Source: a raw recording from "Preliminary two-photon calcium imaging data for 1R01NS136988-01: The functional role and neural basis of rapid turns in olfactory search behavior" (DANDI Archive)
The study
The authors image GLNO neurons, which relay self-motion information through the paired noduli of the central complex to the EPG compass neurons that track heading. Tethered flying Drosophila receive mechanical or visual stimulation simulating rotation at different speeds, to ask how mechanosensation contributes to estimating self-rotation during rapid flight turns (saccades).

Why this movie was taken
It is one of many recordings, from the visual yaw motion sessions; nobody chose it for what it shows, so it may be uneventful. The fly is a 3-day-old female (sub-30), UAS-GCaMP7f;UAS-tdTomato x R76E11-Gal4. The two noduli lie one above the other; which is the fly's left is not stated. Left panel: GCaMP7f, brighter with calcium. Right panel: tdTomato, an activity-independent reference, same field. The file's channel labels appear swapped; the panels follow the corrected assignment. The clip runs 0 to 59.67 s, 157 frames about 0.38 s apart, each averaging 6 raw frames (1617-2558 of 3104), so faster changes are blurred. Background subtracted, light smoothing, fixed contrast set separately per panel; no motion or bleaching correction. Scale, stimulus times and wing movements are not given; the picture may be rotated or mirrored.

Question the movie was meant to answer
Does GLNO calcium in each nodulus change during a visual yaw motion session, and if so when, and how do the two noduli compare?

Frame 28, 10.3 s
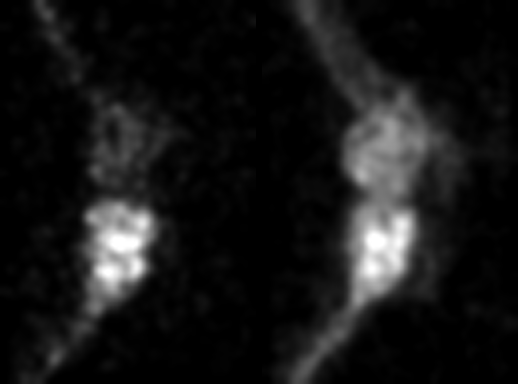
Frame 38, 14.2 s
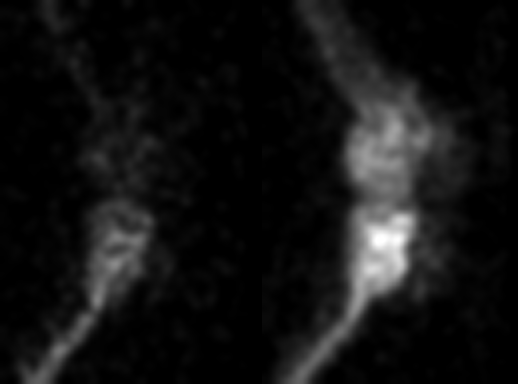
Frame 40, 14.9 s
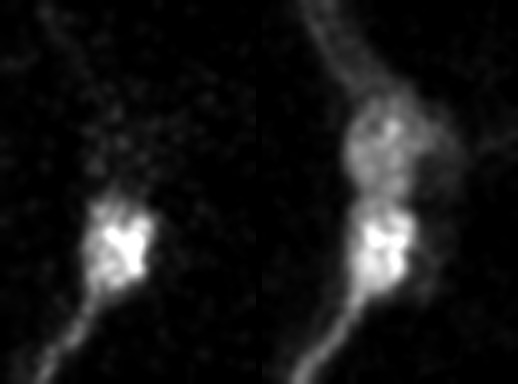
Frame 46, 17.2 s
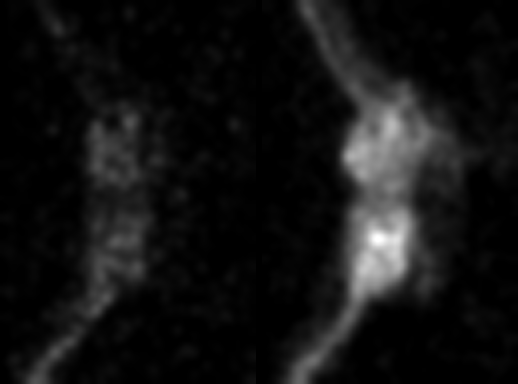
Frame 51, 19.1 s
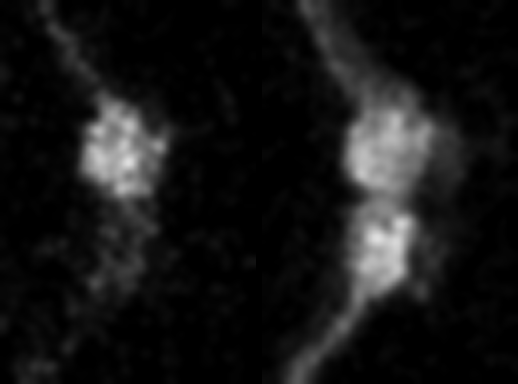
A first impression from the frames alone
Brain movement may cluster around switches of the dominant side. Frames: at 9.9 s tdTomato is dimmer and the tracts are smeared, one frame before the flip to the lower side at 10.3 s. At 34.8 s tdTomato blurs again, shortly before the flip at 35.6 s. Later handovers also fall in blurred frames. Earlier notes treat movement only as a nuisance. Inference: if brain displacement reflects the fly's own movement or steering effort, it could mark self-generated turns and help separate them from imposed visual motion. Some blurred frames (36.3, 40.9-41.3, 57.0 s) do not accompany a switch, and many switches show no blur, so the link is unproven.

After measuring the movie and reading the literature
Brain jitter shows no clear link to switches
In this fly 6 of 15 flips of activity between the two noduli came within about a second after a blurred or dim frame began, against 5.5 expected by chance, so the apparent link between brain movement and flips is not supported here, although a weak link across flies is not excluded.

Two limits come first. No wing-stroke trace, stimulus log or unaveraged frames were available, so whether any blur reflects steering could not be tested. And one pooled result went against my reading.

When a tethered fly sees the world turn, GLNO neurons of the two noduli trade dominance. The first reader saw the red reference blur near some handovers and asked whether brain movement marks self-made turns.

The blurred frames are real: at 9.9 and 34.8 s the red image dims and softens and the stabilisation edge widens by 2.5-2.8 SD; 49.3 s is weak. Clustering is not supported in this movie. A blurred or dim frame fell in or just before 6 of 15 switches; 5.5 were expected (p 0.47). Mean blur was -0.21 SD (p 0.90) and dimness -0.33 (p 0.93). An effect of 1 SD at every switch would have been detected, a small or rare one not.

Across five visual movies from four flies the picture is less clean. With a linear calcium correction, 22 of 78 switches had a blurred frame against 14.1 expected (p 0.014). With a nonlinear correction it was 19 against 13.6 (p 0.055), and template fidelity and dimness showed no excess (15 vs 14.9; 13 vs 14.4). One of five other movies was individually above chance (6 of 14, p 0.04, uncorrected). Red brightness follows green (r 0.5-0.9), consistent with bleed-through, so calcium handover itself can alter the red picture. I read the excess as mostly that plus multiple testing, but a weak link is not excluded.

Much of the switching follows a shared clock. A sinusoid of about 12.4 s fitted only to other flies correlated 0.58-0.75 with each movie's dominance, and 47 of 78 switches fell on its crossings against 21.7 at random phase (p 0.0005). That the visual programme drives it is inference. The remaining 31 switches carried 0.39 SD of blur, falling to 0.14-0.26 under stricter correction, with the opposite sign in this movie. Sideways displacement correlated with dominance change in three of six movies, at conflicting lags and signs.

Averaging six raw frames turns motion into blur and can make handovers look dim on both sides, and the blurrier last third is a property of this excerpt. Nearest print is PMC12214772, where larval brain motion confounds calcium imaging and tracks crawling; paired-nodulus turn signals are known for P-EN neurons (PMC5440168). Nothing new is left as supported. Raw frames, registration shifts and wing-stroke data would settle it.

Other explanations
1) Motion marks self-generated turns (about 6%). For: 31 off-rhythm switches pooled, blur z 0.39, p 0.001-0.002. Against: -0.24 in the main movie; 0.26 (p 0.024) after nonlinear correction and 0.14-0.22 (p 0.07-0.13) at other tolerances; tract 0.01 and fidelity -0.07, though these two measures are less sensitive. Post hoc. No behaviour trace, so cause is untested.
2) A weak, unsigned blur accompanies switches in general (about 12%). For: 22 of 78 vs 14.1, p 0.014. Against: 19 of 78, p 0.055, after nonlinear correction; absent in other measures.
3) Signed sideways displacement tied to the rate of dominance change (about 10%). 3 of 6 movies, circular p 0.007-0.009; other-movie surrogates p 0.041, <0.001 and 0.005. Against: lags -3, -2, +3 and sign conflict; 3 of 6 null (p 0.072-0.68); in main mostly the first half.
4) Motion fakes the switches (below 3%). Against: GCaMP swings several-fold in opposite directions for many frames.
5) Motion locked to hardware: no clear evidence; main displacement and blur R2 0.034 and 0.019 at the rhythm (chance about 0.013), but rec_16171165 displacement 0.083, with no formal test.

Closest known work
Nearest: PMC12214772 (opened). Freely crawling Drosophila larvae; brain motion confounds calcium signals and can correlate with behaviour, a red reference corrects it, and brain motion serves as a stride clock. Same: motion as nuisance and as behavioural readout. Differs: larva, crawling, no noduli.
PMC5440168 (opened, passages): walking flies, P-EN calcium in paired noduli correlates with rotational velocity. Differs: P-EN not GLNO, walking; brain motion not analysed in passages read.
PMC6283239 (not opened, listing): nodulus neuron anatomy.
Left as new: nothing supported; a flight GLNO motion-switch link would be new but is not shown.

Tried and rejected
Could projection, averaging or excerpting produce it? Yes, in part. Each frame averages 6 raw frames, so motion within 0.38 s becomes blur, and a handover within a frame looks like two dim sides; order within a frame is lost. Prior stabilisation removes shift and leaves edge fill. A single plane cannot separate axial motion from dimming. The 60 s excerpt gives only 15 switches; the late blurred block is specific to it. No duplicate frames; 0.06% of pixels saturated.
Rejected: raw sharpness and brightness (calcium-contaminated); all-row fill (redone tract-free); direction split; on/off-rhythm split. Tract peakiness and template fidelity scored frame 27 at only 0.5, so their nulls weigh less. Many windows and metrics were tried without multiple-test correction, so isolated p values of 0.01-0.05 are expected.

